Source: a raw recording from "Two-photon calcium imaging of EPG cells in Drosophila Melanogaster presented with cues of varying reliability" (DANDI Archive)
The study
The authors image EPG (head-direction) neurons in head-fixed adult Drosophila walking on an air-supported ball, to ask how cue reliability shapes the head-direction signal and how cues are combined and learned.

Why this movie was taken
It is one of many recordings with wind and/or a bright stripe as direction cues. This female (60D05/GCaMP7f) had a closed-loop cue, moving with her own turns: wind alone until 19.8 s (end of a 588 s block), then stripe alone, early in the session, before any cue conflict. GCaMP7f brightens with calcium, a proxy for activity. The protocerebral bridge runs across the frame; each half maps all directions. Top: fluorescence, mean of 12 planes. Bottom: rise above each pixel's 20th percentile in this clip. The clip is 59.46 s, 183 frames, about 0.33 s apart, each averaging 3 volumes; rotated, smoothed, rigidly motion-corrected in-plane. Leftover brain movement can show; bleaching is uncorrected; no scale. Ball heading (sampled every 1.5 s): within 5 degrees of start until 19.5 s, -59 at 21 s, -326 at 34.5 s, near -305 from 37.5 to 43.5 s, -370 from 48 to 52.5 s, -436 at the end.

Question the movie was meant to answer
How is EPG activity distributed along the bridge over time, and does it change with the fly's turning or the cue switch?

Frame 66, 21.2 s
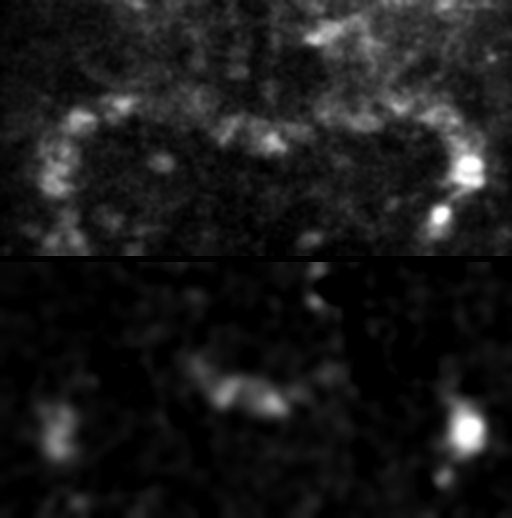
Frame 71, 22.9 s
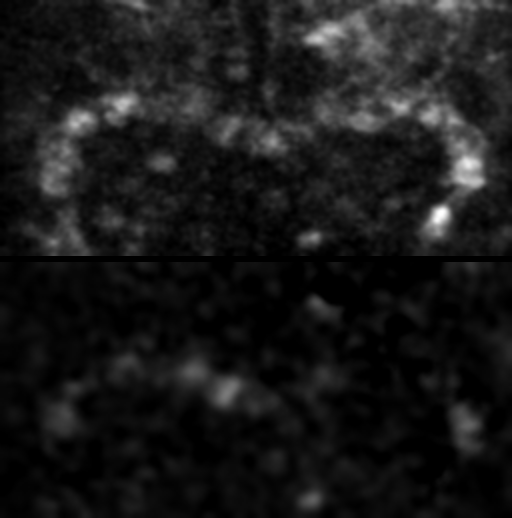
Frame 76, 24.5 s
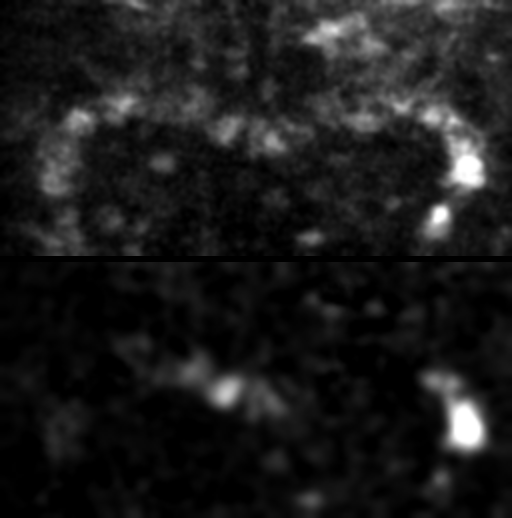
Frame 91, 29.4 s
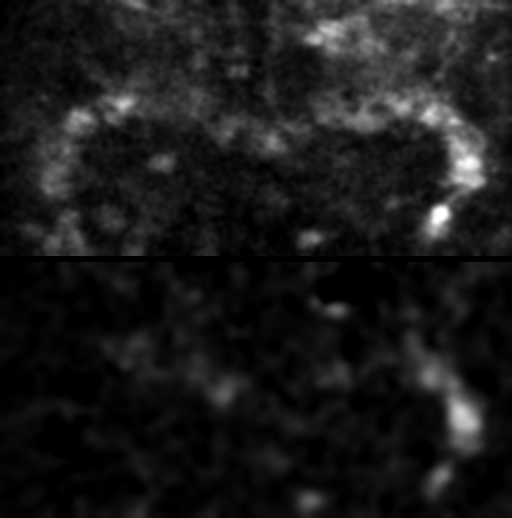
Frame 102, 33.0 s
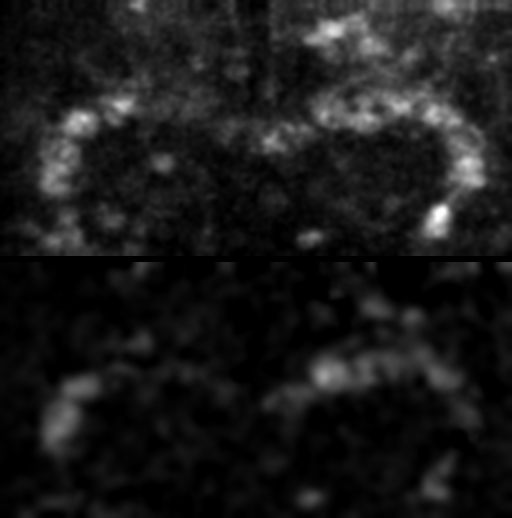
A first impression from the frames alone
One ring position acts as a favoured, high-amplitude site that recaptures the bump. Seen: after excursions at 21, 54 and 56 s the bump falls back to the same lateral glomeruli, and the largest surges (24.5-27.8, 55.2 and 57.2-58.5 s) occur there. The 57.5 s return has no recorded turn back. At this site the lateral copy far exceeds its partner, whereas at the 34-46 s site the two copies are nearly equal. When the bump is away (37-44 s) the lateral glomeruli are not exceptionally bright in raw fluorescence, so high resting fluorescence alone does not explain the peak. Inference: uneven excitability or synaptic weights may make the ring lumpy, with a preferred state; a direction learned during the long wind block is the alternative.

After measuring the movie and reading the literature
Compass hotspot mostly reflects uneven sensor brightness
In one minute from one fly, the compass signal looked unusually strong and sticky at one spot, but the strength largely vanishes once uneven resting brightness is divided out, and evidence for stickiness is too weak to separate from the fly's own heading and a poorly tracked new cue.

The needed test, bump phase against heading over the full session, could not be run here. What follows concerns 183 frames from one fly, with five other flies as comparison.

EPG neurons send two copies of the compass bump to the bridge. The bump alternates between right-lateral with left-medial glomeruli (A, 137 frames) and left-lateral with right-mid glomeruli (B, 44 frames, one long visit). The reader correctly saw returns to A and large raw surges there.

The high-amplitude claim does not survive normalisation. The right lateral bin has the brightest baseline of the bridge and still ranks second of 16 with the bump elsewhere, contrary to the reader's control; its partners are among the dimmest. The raw rise is about threefold larger on the right, but in dF/F the right copy is 0.51-0.86 of the left. Over both copies A and B do not differ detectably in any of six baseline settings (p 0.18-0.74), though A is higher in four. Resting brightness correlates with raw rise in 6 of 6 flies, and dF/F varies less with phase here than in any of the other five. Against this, one surge (24.5-27.8 s) is present in both copies. Ratio measures over-correct dim bins, and why resting brightness is uneven is untested.

Recapture is weaker than described. One of three returns (57-58.5 s) clearly lacks a recorded turn; one follows a turn back; one is mixed. Re-entry at 48 s coincides with the starting heading modulo 360, and the offset returns near its first value, although the jump itself has almost no recorded turn. Occupancy is no more concentrated than heading, but that test has only 18% power for weak pinning.

One departure is seen: from 21 to 31.5 s the fly turned 128 deg and the bump stayed. Similar stalls occur in 2 of 5 other flies. Drift toward a fixed phase reaches p = 0.04 in 1 of 6 flies, uncorrected, and 0.18 without one step.

The 12-plane mean, three-volume averaging, in-plane-only correction and the raw-unit lower panel could produce the apparent strength and clip it; the 60 s excerpt, 1.7% of the session, could produce apparent preference; neither creates the bump's shifts between A and B.

My reading is uneven resting brightness for strength, and heading plus imperfect registration to a newly presented stripe for position. The second is inference, in line with the source paper's minutes-long restabilisation. The nearest opened study, PMC11537979, found no stereotyped preferred orientations in darkness. Nothing new is established; a weak preferred state remains possible.

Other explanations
A. Lumpy ring with an intrinsic preferred state (about 10%).
- For: residual drift depends on phase in this fly, 1 of 6 (R2 0.28, stable phase 259 deg, p 0.042-0.044); lag over 100 deg at 21-31.5 s; a -33 deg return without recorded turn.
- Against: uncorrected for six flies and for post hoc choice of clip; dropping the 46.5-48 s step gives p 0.18, other single drops 0.04-0.07; moving steps alone 0.69 (15 steps, low power). Drift-test power is 63% for pinning 0.3 and 95% for 0.6 (noise scaled to 70%, so optimistic). Weak pinning is not excluded.

B. Direction learned in the wind block (about 15%). The offset's return near its wind-block value fits; its roughly 150 deg shift at 22-46 s does not unless the anchor is intermittent. Not testable without stripe azimuth and later blocks.

C. Heading sampling or ball jitter (contributing, not quantified). Fast there-and-back turns could hide at 46.5-48 and 57-58.5 s.

D. Bright process below the right lateral tip entering the ROI (partial). The blob correlates 0.76 with that bin. The 12-plane mean prevents separation.

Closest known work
PMC11537979 (opened) is nearest. It measures residual bump velocity against bump position in darkness, in the ellipsoid body, and reports no apparent stereotyped drift in several well-tracking flies; it notes heterogeneity could make a bumpy landscape. Same: the test idea. Different: cue present, bridge, one clip, one preferred site rather than 8- or 16-fold patterns.
PMC12321575 (opened): source paper; cue familiarity and Hebbian weights explain offset and accuracy; no site preference in what was read.
PMC9729112 (abstract only): dopamine-gated head-direction plasticity.
What is left as new: nothing established.

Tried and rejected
- Duplicated frames: none.
- Display clipping: up to 17% (top) and 35% (bottom) of right-lateral pixels in the 24.5-27.8 s surge; 0.4% at 48-52.5 s, where the copy ratio is the same. Clipping understates the right copy in the surge.
- Movement state at A: still 0.78, turning 0.80 dF/F, no difference.
- Brain motion: bump amplitude correlates 0.34 with one off-bridge patch and 0.02 with another; the first patch is 10% brighter in the surge (14.7 against 13.4 grey levels), so a small background share is possible. Axial motion cannot be checked.
- False positives: drift test 3%, occupancy test 3% with no pinning injected.
- Decode limits: fixed period near half the bridge; fly 58 has weak midline signal and poor heading agreement, fly 56 was still for much of its clip, so their drift nulls are weak.

